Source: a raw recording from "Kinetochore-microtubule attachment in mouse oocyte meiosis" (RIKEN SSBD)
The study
The authors film live mouse oocytes in meiosis I and test how the stability of kinetochore-microtubule attachments is regulated over time, including the roles of Aurora B/C kinases, the phosphatase PP2A-B56, and the stretching of bivalents (paired homologous chromosomes).

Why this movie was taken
The collection follows kinetochores and chromosomes in oocytes with Aurora B/C activity manipulated. The archive says the Aurora B/C inhibitor AZD1152 was added 3 h after nuclear envelope breakdown, but the frame of addition and the stage at the first frame are not recorded, and the set may include untreated controls; the file name contains "AZD". Left: confocal fluorescence, maximum projection of 17 planes 1.5 µm apart; green is mEGFP-CENP-C (kinetochores), magenta is H2B-mCherry (chromosomes). Right: transmitted light, middle plane only. 43 frames, about 5.07 min apart, 0 to 212.8 min; 0.119 µm per pixel, each field 30 µm. Microtubules are not labelled, and the projection hides depth. Whole-field jumps are probably microscope re-centring. Images are smoothed with fixed contrast per channel (gamma 0.8); bleaching is uncorrected.

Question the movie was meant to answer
How do the positions and arrangement of kinetochores and chromosomes change over time in the oocyte, and does inhibiting Aurora B/C affect this?

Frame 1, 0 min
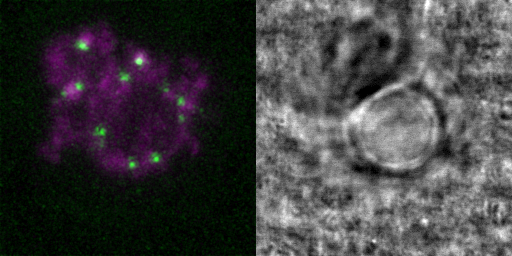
This is a mouse oocyte preparing for its first meiotic division. Each of its 20 bivalents holds two homologues joined by crossovers and arm cohesion, and the sister kinetochores of each homologue normally act as one unit. After nuclear envelope breakdown, microtubules build a spindle without centrosomes, and the kinetochores must attach so that the homologues are pulled toward opposite poles. In other work, Aurora B/C destabilises attachments by phosphorylating kinetochore proteins, while PP2A-B56 opposes it. Attachments become more stable over hours as bivalents are stretched. Adding AZD1152 late would test whether Aurora B/C is still needed to keep attachments correctable.

The oocyte still appears to be in prophase arrest or just leaving it, with its chromosomes not yet individualised. H2B-labelled chromatin is diffuse over about 20 µm and thins out over a smooth sphere roughly 10 µm wide, which is most likely the nucleolus, still intact. CENP-C forms only about a dozen foci, far fewer than the 40 sister-kinetochore pairs expected, so centromeres are probably clustered in chromocentres; several sit around the nucleolar rim, and a few coincide with dense H2B. If the envelope is intact, microtubules cannot yet reach the kinetochores, and the planned drug addition lies hours ahead.

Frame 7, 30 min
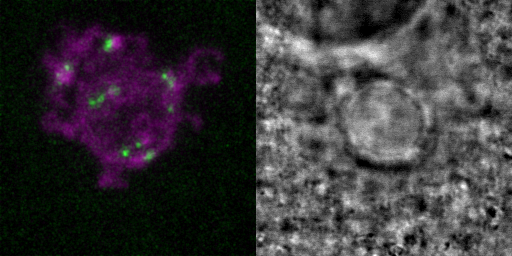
The oocyte is rearranging its prophase chromatin but has not yet built separate bivalents. H2B threads push out from the mass: one arm lengthens from about 5 min and ends as an open loop by 25–30 min, while a blunter stub grows on the opposite side. Chromatin also outlines the nucleolus more clearly. This probably reflects early condensation, with threads drawing together between their attachments to the nucleolus or envelope, although nuclear rotation in projection could produce some of it.

The CENP-C foci shift gradually and change neighbours, and some clusters loosen into several spots, yet only about a dozen remain resolvable, so centromeres still seem grouped. They show no convergence or alignment that would suggest spindle capture.

The nucleolus persists at about 10 µm. Its side facing the dark neighbouring body looks flattened until about 15 min, then it rounds as the two separate, suggesting a deformable body. Its survival argues that envelope breakdown has not long passed, if it has occurred at all.

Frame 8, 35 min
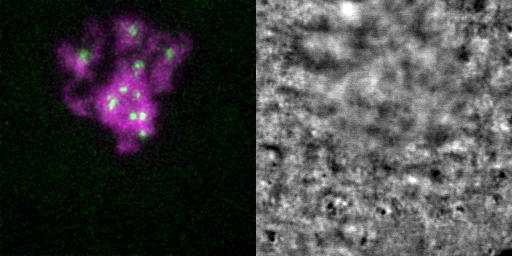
The oocyte has most likely just broken down its nuclear envelope, and its chromatin is collapsing inward. Within one 5-min interval, the H2B territory shrinks from about 20 to 16 µm, and much of it packs into a dense core 7–8 µm across, filling the hollow where the nucleolus sat. The nucleolus is no longer visible in transmitted light. The dark neighbouring body has gone too, so a change of focus or field may contribute, but only loss of the nucleolus readily explains the chromatin filling that space.

The stronger H2B signal probably reflects crowding of existing chromatin as its anchorage to the envelope and nucleolus is lost, since the total H2B signal barely changes. CENP-C on chromatin away from the foci rises more, about doubling while H2B there rises by about a third. Probably a cytoplasmic pool of the tagged protein can now reach the chromosomes, which supports envelope breakdown.

Several thick, CENP-C-bearing lobes still trail outside the core. About a dozen foci remain, some as close pairs, with no alignment, so bivalents are not yet resolved.

If breakdown is at 30–35 min, adding AZD1152 three hours later would fall around 210–215 min, leaving nearly all of this recording before the drug.

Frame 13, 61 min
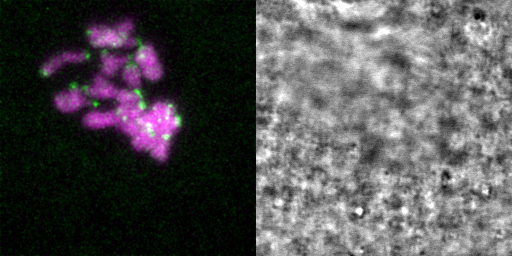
The oocyte is resolving its collapsed chromatin into separate bivalents and breaking up its centromere clusters, while CENP-C briefly coats its chromosomes. Away from the kinetochores, CENP-C signal on the threads and lobes about doubles again by 46 min, then begins to fall by 61 min, although H2B does not fall with it. Probably tagged protein admitted from the cytoplasm binds chromatin loosely and is then lost or outcompeted; the movie does not show which.

CENP-C also gathers into a few large clusters within the dense core at 41–46 min, which loosen from 51 min into roughly two to three dozen smaller foci. This supports the earlier chromocentre reading, although projection still hides some kinetochores.

H2B threads and lobes meanwhile become short, sharp-edged rods, probably through condensin-driven compaction. One curved bivalent, about 6 µm long, now carries CENP-C at both ends, as expected for two telocentric homologues joined through their arms. Several rods have come free, but a dense, unresolved group remains at one side.

Early microtubules probably help pull the clusters apart, but condensation and loss of nuclear anchorage could also do so. The set spans about 19 by 14 µm, with no belt or common axis, so the kinetochores give no evidence yet of stable bipolar attachment.

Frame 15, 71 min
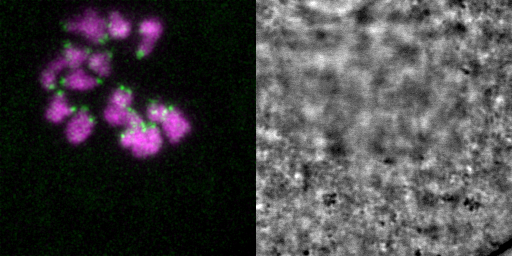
The oocyte is finishing the separation of its bivalents and spreading them around a chromatin-poor space. The dense group loosens at 66 min and splits into several compact bodies by 71 min, though one tight cluster still hides its members. The set lengthens only slightly, from about 19 to 20 µm, but its narrow dimension widens from about 14 to 17 µm, so the chromosomes are opening around the space rather than scattering.

CENP-C increasingly lies on the side of each bivalent facing this space or a neighbour, with chromatin bulk outward. It is clearest in the formerly dense group, whose foci line its inner edge, and in a rod with CENP-C at its inward tip. In other mouse oocytes, early microtubules form an apolar spherical spindle and chromosomes move along its surface (PMC12457643). That is probably happening here, although projection could create part of the open arc.

One bivalent carries CENP-C at opposite ends, but many show paired foci on one side. Without a shared axis, this argues against widespread stable bi-orientation; Aurora B/C inhibition is probably not yet being tested.

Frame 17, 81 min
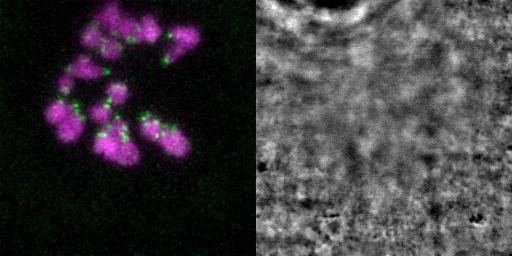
The oocyte keeps its bivalents around the same chromatin-poor space while neighbours separate, more like early spindle assembly than alignment. Between the pair at one end of the arc and the dense group, a clear gap has opened by 81 min. Two small H2B bodies beside that group move from about 2 to 3 µm apart, with CENP-C foci facing each other across the gap.

The hooked bivalent now shows CENP-C on both limbs, both foci toward the space and its bend outward. This strengthens the kinetochores-inward, arms-outward reading, probably with kinetochores held at the surface of a microtubule ball and arms pushed out. Another bivalent tapers toward one inward CENP-C focus, suggesting pulling there; its opposite end is now dim, perhaps because it has rotated.

The dense group's foci still line its inner side. With no belt or shared axis, correct bi-orientation is probably still rare.

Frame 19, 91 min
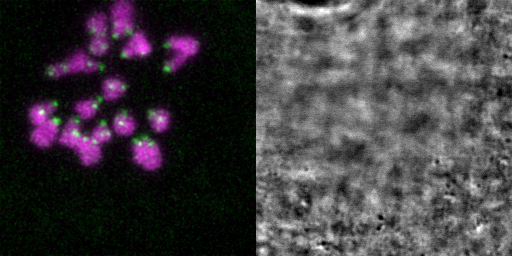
The oocyte is still individualising its bivalents, and about 15 bodies can now be told apart, approaching the expected 20. The elongated pair shows three lobes by 86 min and becomes two round bodies plus a larger oval by 91 min. The dense group also opens into separate pieces. The left-hand pair moves about 2 µm outward while the hooked bivalent stays nearly in place, so the set widens slightly, possibly as the microtubule mass grows.

Most CENP-C still lies inward, most clearly as a cap on the oval. The tapered body changes: its small neighbour swings outward by 86 min, giving a 6–7 µm chain with CENP-C at both ends. This could be one bivalent pulled from both sides, but extra foci along it also allow two overlapping bivalents. Of the two facing small bodies, one no longer points its foci at the other, so they are probably separate bivalents reorienting. With no shared axis, stable bi-orientation still looks uncommon.

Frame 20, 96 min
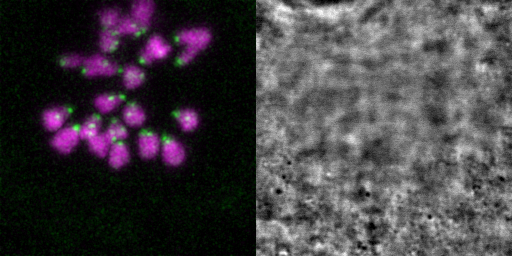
The oocyte has nearly finished individualising its bivalents, about an hour after the presumed envelope breakdown. Close to 20 H2B bodies can now be told apart, although those at the field edge still overlap. The oval with the broad CENP-C cap becomes two elongated bodies, each with a cap of foci at its inward end, so it was probably two neighbouring bivalents rather than one. Another compact body comes free of the formerly dense group, and the left-hand pair opens a narrow cleft. The set stays about 20 µm across, so it is rearranging locally rather than expanding.

The two new caps and the left-hand pair's foci still point inward with arms outward, consistent with kinetochores held at a microtubule mass.

The chain now looks like a thin arm beside a wider body with CENP-C at opposite ends, about 4 µm apart. This favours two overlapping bivalents, the wider one possibly pulled both ways, though shape alone cannot prove tension. No belt or shared axis has formed.

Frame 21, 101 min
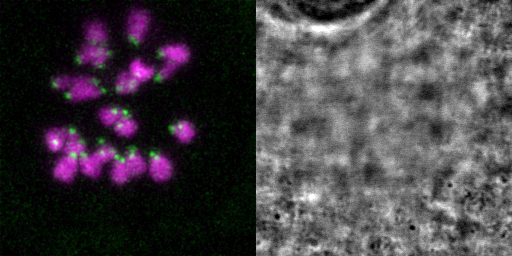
The oocyte's nearly separate bivalents are now reshuffling locally while most kinetochores still face inward. Relative to the others, the two central bodies close from about 3 to 2 µm, and the tapered body meets the round one beside it. Two neighbours in the lower row also come together. These paths converge without a common direction, as expected if individual chromosomes are sliding or pivoting on a microtubule mass. Projection could make bivalents at different depths seem to touch.

In the lower row, CENP-C caps line the inner edge with arms outward. In a bi-oriented plate, each bivalent would instead carry kinetochores on opposite sides. The hooked bivalent also keeps both foci inward. The wide body of the chain is the exception: its end foci stay about 4 µm apart, consistent with early two-sided attachment though not proof of it. The set's longest and shortest dimensions hardly change, at about 23–24 and 18.5 µm, so the chromosomes are rearranging without drawing together, and no belt has formed.

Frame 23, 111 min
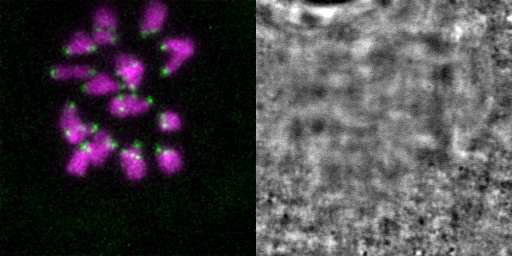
The oocyte is still reshuffling bivalents locally, and more of them now carry kinetochores at opposite ends. The former chain resolves into two bodies by 111 min: a slender rod with CENP-C at both tips, about 5 µm apart, and an oval with foci about 4 µm apart. This settles the earlier doubt in favour of two overlapping bivalents. Both are probably engaged from two sides, although lateral contacts with microtubules could produce the same shape.

The two central bodies turn and overlap at 106 min, then form one elongated profile with CENP-C at one tip. The tapered body's neighbour parts from the round one at 106 min, then overlaps it again, suggesting mobile chromosomes, though depth could hide gaps. At the lower left, a compact group elongates.

The rod and oval lie nearly parallel, but the hooked bivalent and lower row still face their kinetochores inward. A common spindle axis is therefore not established.

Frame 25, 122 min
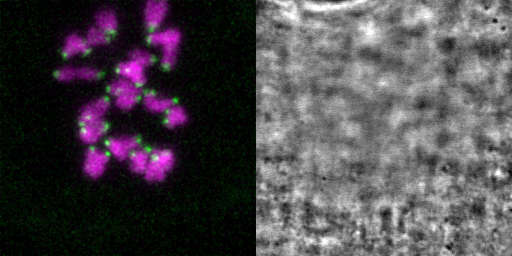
The oocyte is drawing its bivalents closer together, and chromosomes are changing partners faster than any plate is forming. The two central bodies part again at 117 min, so the elongated profile at 111 min was two overlapping bivalents. One is now a short rod with CENP-C at both ends, meeting the small right-hand body, while the other overlaps the oval, which has slid about 2 µm inward. In the lower row, a wide gap closes by 117 min, and a bivalent leaves the lower-left group for this cluster by 122 min, its end foci about 4 µm apart.

The slender rod's kinetochores go from about 4.8 µm apart at 111 min to 4.4 at 117 and 5.2 at 122, so their spacing fluctuates without a clear trend. Changing pull or simple tilting could both do this, and it is not good evidence of rising tension. More bivalents now seem engaged at both ends, but their axes differ and the hooked and small right-hand bivalents keep both foci inward. Probably early, still-changeable microtubule contacts are moving them along an immature spindle.

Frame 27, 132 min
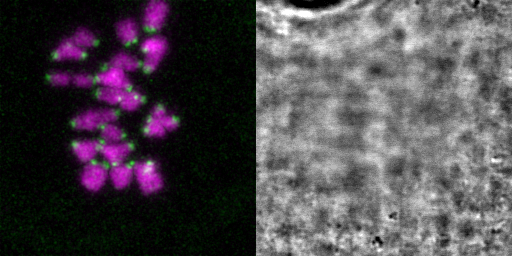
The oocyte now appears to be organising its bivalents along a common axis, the first good evidence here of a bipolar spindle. The lower-left group opens by 127 min into separate bivalents. One swings crosswise, and its end foci move from about 3 to 5 µm apart. By 132 min it lies nearly parallel to the slender rod, the upper central bivalent and others, with CENP-C at opposite ends, so the chromosomes form a loose stack across the presumed axis. The rod's end foci stay about 5 µm apart, but its H2B thins in the middle by 132 min, as expected if the homologues are pulled apart while still joined.

At both ends of the stack, bivalents keep paired foci inward and arms outward. In other work, chromosomes congress along the spindle surface to the rim of the future equator, forming a prometaphase belt (PMC12457643), and this is probably that stage seen edge-on. The right-hand pair folds into a compact, off-axis cluster, so bi-orientation is incomplete. Shared orientation does not prove stable attachment.

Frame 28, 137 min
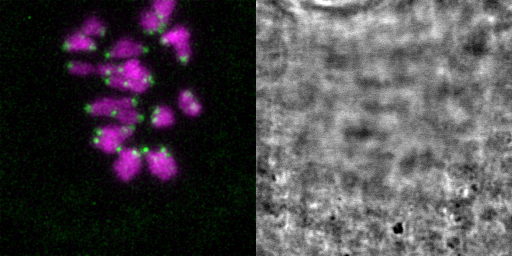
The oocyte keeps its bipolar arrangement for another interval, which strengthens the belt reading, while its stragglers are still being sorted. Several central bivalents remain nearly parallel with CENP-C at opposite ends. The longest keeps its foci about 5.3 µm apart, and the upper central bivalent, now clear of its neighbour, holds about 4.5 µm. Such steady spacing suggests sustained two-sided pull, although unlabelled microtubules leave attachment unproven.

The off-axis cluster splits into two bivalents about 3.5 µm apart, so it was overlapping or touching chromosomes. The inner one moves about 1 µm toward the stack with both foci facing it, while the other stays outside. They probably have different microtubule contacts, the inner one perhaps being drawn in through still-changeable attachments.

The lower bivalents now overlap, with three outer bodies reduced to two; rotation of the spindle could explain this. Their foci still face inward, so bi-orientation probably remains incomplete.

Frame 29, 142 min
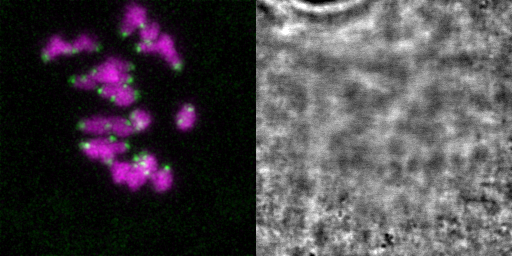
The oocyte is bringing one of its stragglers into the chromosome belt. The inner off-axis bivalent moves roughly 2 µm relative to its neighbours and reaches the end of the longest bivalent, while the outer one keeps nearly the same distance from the stack and is now about 5 µm from its former partner. Movement of just one, with its kinetochores leading at 137 min, fits transport along microtubules, probably by motors or lateral contacts, although contact could be overlap in depth.

The longest bivalent keeps its end foci about 5.5 µm apart, and the one beside it now lies parallel, with CENP-C at opposite ends nearly 5 µm apart, consistent with continued two-sided pull. The upper central bivalent merges into the neighbouring group, and a gap opens between that group and the long one, so belt spacing is still changing.

Three outer bodies reappear at the lower end, so their earlier reduction to two was overlap. Their CENP-C still crowds inward, leaving bi-orientation there unproven.

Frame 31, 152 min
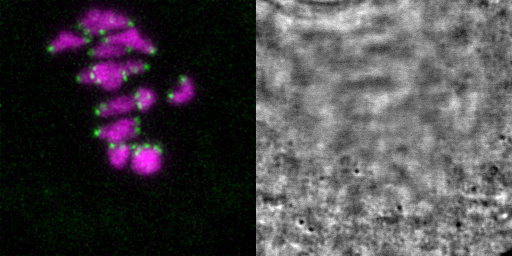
The oocyte is extending its bipolar order along the chromosome belt about two hours after presumed envelope breakdown, probably still before the drug. The obliquely oriented bivalents at the upper end turn into line, so by 152 min most bivalents form roughly parallel tiers with CENP-C at opposite ends. Leaving out the straggler, the set narrows along the presumed spindle axis from about 16 to 12 µm, as expected of congression toward the equator. It also shortens across that axis, from about 23 to 20 µm, so the belt is becoming more compact in both directions, though rotation may contribute.

The outer straggler is about 1 µm closer to its former partner by 147 min and bends open, its foci going from about 1.8 to 2.4 µm apart. Both kinetochores still lead toward the belt, so it is probably being drawn in without yet being bi-oriented.

At the lower end, three bodies become two, the larger with several CENP-C foci along its inner edge, probably superimposed bivalents with arms outward.

The "longest bivalent" briefly spans over 7 µm with internal foci, then appears about 4.6 µm long, so it was probably overlapping bivalents, and its earlier steady length is weaker evidence of tension.

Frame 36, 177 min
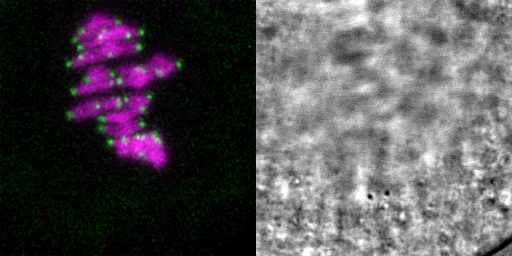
The oocyte brings its last outlying bivalent to the belt, but alignment is not yet tight. The straggler hangs back until 157 min. By 162 min it stretches toward the belt, one CENP-C focus leading to contact and the other about 3 µm behind, as if one kinetochore had been captured and pulled in first. By 167 min it has left that place, and a new round body of similar area sits beside the lower group, both foci toward the belt. The lower group gains about one straggler's worth of H2B, while the tiers above gain much less, so it most likely swung about 6 µm round to the belt's end rather than joining the nearby tier. That fits chromosomes congressing along the spindle surface to the equator's rim, as described in other mouse oocytes (PMC12457643). A bivalent emerging from behind the group cannot be fully excluded. By 172 min the round body has merged with the group.

The oblique upper bivalent falls into line by 172 min, and gaps between tiers narrow, consistent with continued congression. One tier instead lengthens to about 12 µm, protruding about 4 µm beyond its neighbours. With its internal foci it must be several overlapping bivalents, at least one probably displaced poleward. The lower group still holds CENP-C inward and arms outward, so bi-orientation there remains unproven. By the earlier estimate, the drug is still 30 min or more away.

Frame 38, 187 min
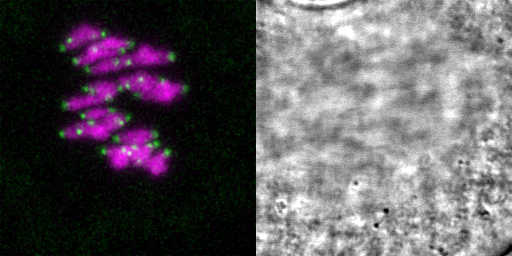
The oocyte keeps its bipolar belt, but the belt has not tightened, and the two displaced-looking chromosomes now appear stretched between both sides. By 182 min the overlong tier resolves into an inner group and two neighbouring outer bivalents, each about 4.5–5 µm long with CENP-C at opposite ends. That suits two-sided pull better than attachment to one pole only. By 187 min this pair has separated, and each now lies end to end with a bivalent of the inner group. Across the tiers, the set widens slightly, from about 13 to 15 µm.

The offset is largest mid-stack and small at the ends, with a chromatin-free gap inside. A hollow ring of chromosomes seen obliquely would look like this, so my earlier reading of poleward displacement may instead be tilt of the belt, though uneven congression remains possible.

In the lower group, one bivalent comes clear by 187 min with end foci about 4.6 µm apart. Others still crowd CENP-C inward with chromatin outward, so bi-orientation there remains unproven.

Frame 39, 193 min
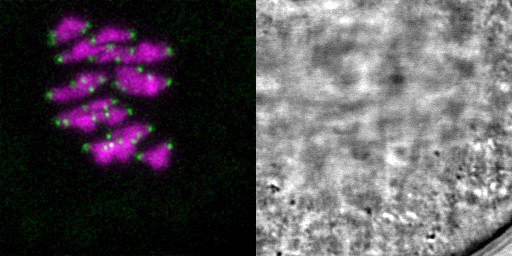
The oocyte keeps its bipolar belt and sorts bivalents locally within it. The set remains about 15 µm wide by 18 µm long, so there is no net tightening. In the middle tier the end-to-end contact has opened into a gap of about 1 µm, so those neighbours were overlapping or touching rather than linked. The group on one side of that gap shortens from about 8 to 6 µm as its bivalents come more into register, which fits balanced sliding along the spindle, although tilt could contribute.

In the lower group, an outer bivalent comes free. Its two CENP-C foci lie about 3.7 µm apart along the belt's axis while its chromatin bulges outward. Kinetochores can thus be spread toward both sides with the arms pushed out, so the earlier "CENP-C inward" appearance here does not rule out bi-orientation. A neighbour's foci also widen slightly, from about 4.5 to 5 µm.

By the earlier breakdown estimate, this is still untreated behaviour.

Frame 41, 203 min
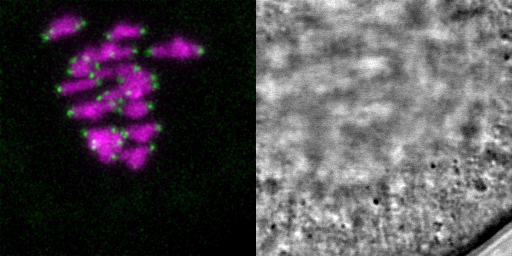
The oocyte is tightening most of its belt while two bivalents at the upper end move outward. The main group narrows along the presumed spindle axis from about 14 to 13 to 11 µm, mainly because the right-hand middle group moves inward, consistent with congression.

Over the first 5 min, the right-hand bivalent of the upper tier detaches from its neighbours' profile and shifts outward by 2–3 µm, ending about 5 µm beyond the group below. The uppermost bivalent becomes offset toward the opposite side. Both keep CENP-C at opposite ends, about 6 and 5 µm apart, so they are probably still pulled from two sides. Their positions could reflect unequal forces or microtubule turnover. Because the belt narrows elsewhere, simple tilt explains this less well than I suggested at 187 min, although twisting of the ring remains possible.

The lower group opens into clearer bivalents, one with end foci 4–4.5 µm apart. The estimated drug time is still slightly ahead, so this displacement cannot be assigned to AZD1152.

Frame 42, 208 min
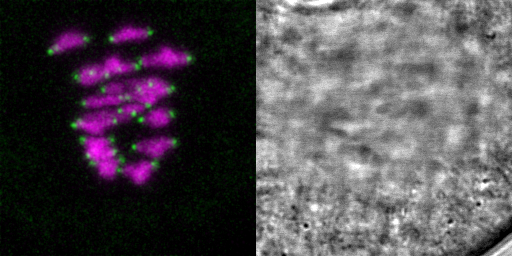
The oocyte is pulling one of its two displaced bivalents back toward the belt, so that outward excursion was transient. Relative to the main group, the right-hand one moves inward by about 3 µm, cutting its protrusion from about 5 to 2 µm, and its inner kinetochore now lies beside that of an upper-tier neighbour. Its end foci stay about 6 µm apart, consistent with both homologues remaining under two-sided pull while force balance or microtubule length changes. The uppermost bivalent instead lags about 1.5 µm further toward the opposite side, so alignment is still regulated chromosome by chromosome.

The main group keeps its 11–11.5 µm width, meaning tightening has paused. In the lower group, bivalents on the two sides part, opening a chromatin-free space about 2 µm across, with end foci 4–5 µm apart on the right. This again resembles a hollow ring of chromosomes, perhaps partly revealed by rotation. By the earlier estimate, this correction precedes the drug.

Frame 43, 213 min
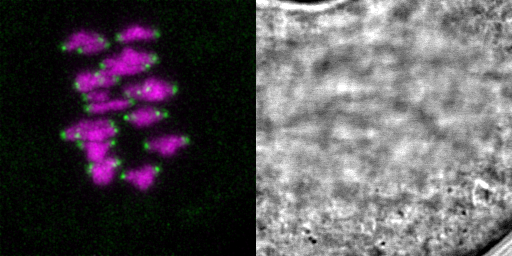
The oocyte draws the displaced right-hand bivalent back into the belt, completing the correction that began at 208 min. It moves inward by about 4 µm in 5 min and now overlaps the tier beside it, with paired CENP-C foci at the outer end suggesting two superimposed bivalents. The uppermost bivalent also returns by about 1.5 µm, so its lag was transient too. Both probably reflect changing force balance or microtubule length.

Congression is not uniform. In the lower half, the left tier and a right-hand bivalent move about 1.5 µm in opposite directions, widening the chromatin-free gap, while the lowest bivalents barely shift. Tilt or twist of a ring-shaped belt could contribute, but local sliding would also fit. Most bivalents keep CENP-C at opposite ends, often 4.5–5 µm apart, consistent with sustained two-sided pull.

The recording ends near the estimated time of AZD1152 addition. It therefore shows spindle assembly and individual realignment, probably before the drug, and cannot show whether the inhibitor changes them.

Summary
Mouse oocytes must separate 20 bivalents using a spindle built without centrosomes, so each pair of homologues has to attach toward opposite poles. At 0–30 min this oocyte holds threadlike prophase chromatin around a nucleolus, with its centromeres grouped in about a dozen CENP-C foci. Between 30 and 35 min the nucleolus disappears and chromatin collapses inward, probably marking nuclear envelope breakdown. CENP-C then coats the whole chromatin, peaking at 46 min, and slowly leaves the arms while staying at kinetochores. By 61–96 min, condensing chromatin resolves into nearly 20 bodies and the centromere clusters disperse. At 71–101 min most kinetochores face a chromatin-poor space with arms outward, probably on a microtubule ball. From 111 min more bivalents carry CENP-C at opposite ends, and by 132 min many share an axis, the first good evidence of bipolarity. From 142 to 152 min the belt narrows along that axis from about 16 to 12 µm, and by about 167 min the last straggler has most likely swung round to one end of the belt. Most bivalents lie in parallel tiers by 177 min. Between 193 and 213 min the belt partly tightens, and displaced bivalents return toward it, without anaphase.

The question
The movie answers the first part well and the second not at all. Kinetochores go from clustered (0 min) to inward-facing around an open space (81 min), mixed in orientation (122 min), then mostly at opposite ends of parallel bivalents (177 and 213 min). This supports progressive bi-orientation, but without labelled microtubules, and in projection, it cannot prove attachment or its stability. If breakdown was at 30–35 min, AZD1152 would be due at about 210–215 min, when this recording ends. Another first-part recording of the session also stops just under 3 h after its nucleolus disappears, which fits a break for adding the drug. It therefore probably shows pre-drug behaviour. Testing Aurora B/C inhibition needs the later recording, if it is the continuation, and matched untreated oocytes.

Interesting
1. Chromatin fills the former nucleolar space within about 5 min (30–35 min). Lost anchorage to nucleolus and envelope could let it collapse, perhaps with cytoskeletal help. I am fairly sure of the collapse but not its cause. Envelope and nucleolar markers, with actin or microtubule depolymerisation, would test this.

2. CENP-C away from kinetochores rises several-fold on chromatin from 30 to 46 min, then fades over the next two hours while H2B and kinetochore foci stay bright, so bleaching alone does not explain it. Another oocyte of the session does the same after its nucleolus disappears. Tagged protein admitted at envelope breakdown may bind chromatin loosely before being lost. I am confident of the change, not of its cause, and an excess of tagged protein could exaggerate it. Staining for endogenous CENP-C and photobleaching recovery would test it.

3. Late in the movie, a bivalent moves outward by 2–3 µm (193–198 min), then returns (203–213 min), its end foci staying about 6 µm apart until overlap hides them. Force balance could shift without either homologue detaching. Confidence is moderate, because twisting of the belt could contribute. Tracking kinetochores in 3D with labelled microtubules, at shorter intervals, would test it.

4. A chromatin-free space inside the belt persists at 213 min, while some lower bivalents have spread kinetochores but outward-bulging arms. The chromosomes may form a ring around central microtubules, as in the prometaphase belt of other mouse oocytes (PMC12457643), with arms pushed outward. I am moderately sure of the ring and less sure of the pushing. The 17-plane stacks could test the ring, and chromokinesin depletion the pushing.

